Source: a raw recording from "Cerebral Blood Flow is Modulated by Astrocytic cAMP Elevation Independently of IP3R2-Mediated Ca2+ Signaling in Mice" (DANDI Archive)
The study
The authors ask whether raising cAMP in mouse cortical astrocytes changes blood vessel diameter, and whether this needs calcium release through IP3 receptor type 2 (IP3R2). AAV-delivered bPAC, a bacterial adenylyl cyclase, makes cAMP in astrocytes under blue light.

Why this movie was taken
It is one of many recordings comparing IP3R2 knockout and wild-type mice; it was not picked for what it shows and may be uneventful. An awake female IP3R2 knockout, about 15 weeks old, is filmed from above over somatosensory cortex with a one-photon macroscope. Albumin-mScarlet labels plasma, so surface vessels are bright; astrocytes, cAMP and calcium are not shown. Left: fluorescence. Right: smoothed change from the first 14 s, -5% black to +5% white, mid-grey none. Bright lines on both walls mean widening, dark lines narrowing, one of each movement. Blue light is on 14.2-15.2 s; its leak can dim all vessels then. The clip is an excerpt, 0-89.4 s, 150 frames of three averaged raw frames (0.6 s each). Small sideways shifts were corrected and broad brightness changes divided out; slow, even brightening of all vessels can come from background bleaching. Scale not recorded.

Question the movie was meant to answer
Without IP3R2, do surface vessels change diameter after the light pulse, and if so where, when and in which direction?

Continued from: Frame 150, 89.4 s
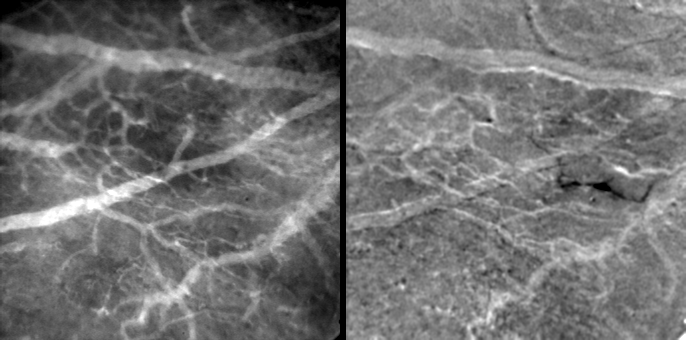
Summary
Pial arteries set cortical inflow through smooth muscle tone, and venules return blood to surface veins. The central trunk is probably an artery: paired wall lines show it widening by about 5% at 6.0 s, before light. It widened more strongly from 14.4 s, peaked at about 13% at 15.6 s and was almost back by 17.4 s. Another brief widening peaked at about 10% at 25.2 s. Smaller swings of 3-7% followed, clearest at 36, 42.6, 51.0, 59.4 and 69 s, then one of about 13% at 78.6 s, each over within seconds. Lower branches tended to run slightly ahead of the trunk, and sometimes darkened slightly afterwards.

The upper trunk is probably a vein. Its tributaries delivered alternating plasma-rich and red-cell-rich blood, which stayed layered as it entered; the pulse at 51.6-53.4 s was clearest. The right-hand trunk is probably venous too, changing mainly in blood content. A thin mid-field vessel draining into it cleared by 3.0 s, filled with dark blood again from 10.8 s and then stayed dark apart from brief plasma gaps that travelled through it. By 89.4 s the artery was near its starting calibre, with some full-width brightening probably from bleaching or blood content.

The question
Partly. Without IP3R2, a surface vessel did change diameter around the light pulse: the central artery and its branches widened at 14.4-16.8 s, most at 15.6 s (about 13%), and were nearly back at 17.4 s. A second widening of about 10% came at 24.6-25.2 s. Slight branch darkening at 26.4 and 39.0 s may be narrowing, but red-cell content could explain it. No venous trunk clearly changed calibre, and no dilation lasted to 89.4 s.

The cause is not resolved. Widening at 78.6 s was as large, and swings preceded the light. Vessels in recordings from two other knockouts also widened by 10-13% within about two seconds of the pulse, which makes pure coincidence less likely; vessels in this animal's other recording changed by 1% or less, though they may not be arteries. Blue light alone dilates arterioles in mice without light-sensitive proteins (PMC5290324). Without a cAMP readout, a bPAC-free light control or a matched wild-type comparison, the movie cannot show that cAMP acted, or that IP3R2 is dispensable.

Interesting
1. The mid-field vessel stayed dark from about 12 s to the end while its neighbours kept exchanging plasma, yet it was not stalled. Plasma gaps crossed it within about 0.6 s at 31.8-32.4 s and 75.6-76.2 s, and its dark stream kept entering the right-hand trunk. It probably carries steadily red-cell-rich blood. Flow is fairly secure; the cell content is inferred from missing plasma dye. Two-photon line scans with labelled red cells could test it.

2. Plasma-rich pulses crossed the upper venous network repeatedly, notably at 39.6-40.8, 51.6-53.4, 55.2-56.4 and 72.0-73.2 s. Venous layering is fairly secure, but their timing did not reliably follow arterial width over the whole movie. Only the right-hand trunk's lower leg tended to brighten about 2-3 s after widening, and weakly. Many trials with diameter and venular brightness measured together could test this coupling.

3. The largest spontaneous widenings, near 6, 51 and 78 s, began with slight tissue movement, whereas the widening at the pulse began before any was detectable. Body movement or arousal may drive the former and light the latter. Confidence is low, because the shifts are a tenth of a pixel or less and sampling is 0.6 s. Fidgets are known to drive arterial dilation in awake mice (PMC8802326), so whisker, body and pupil recordings with bPAC-free light controls could separate them.

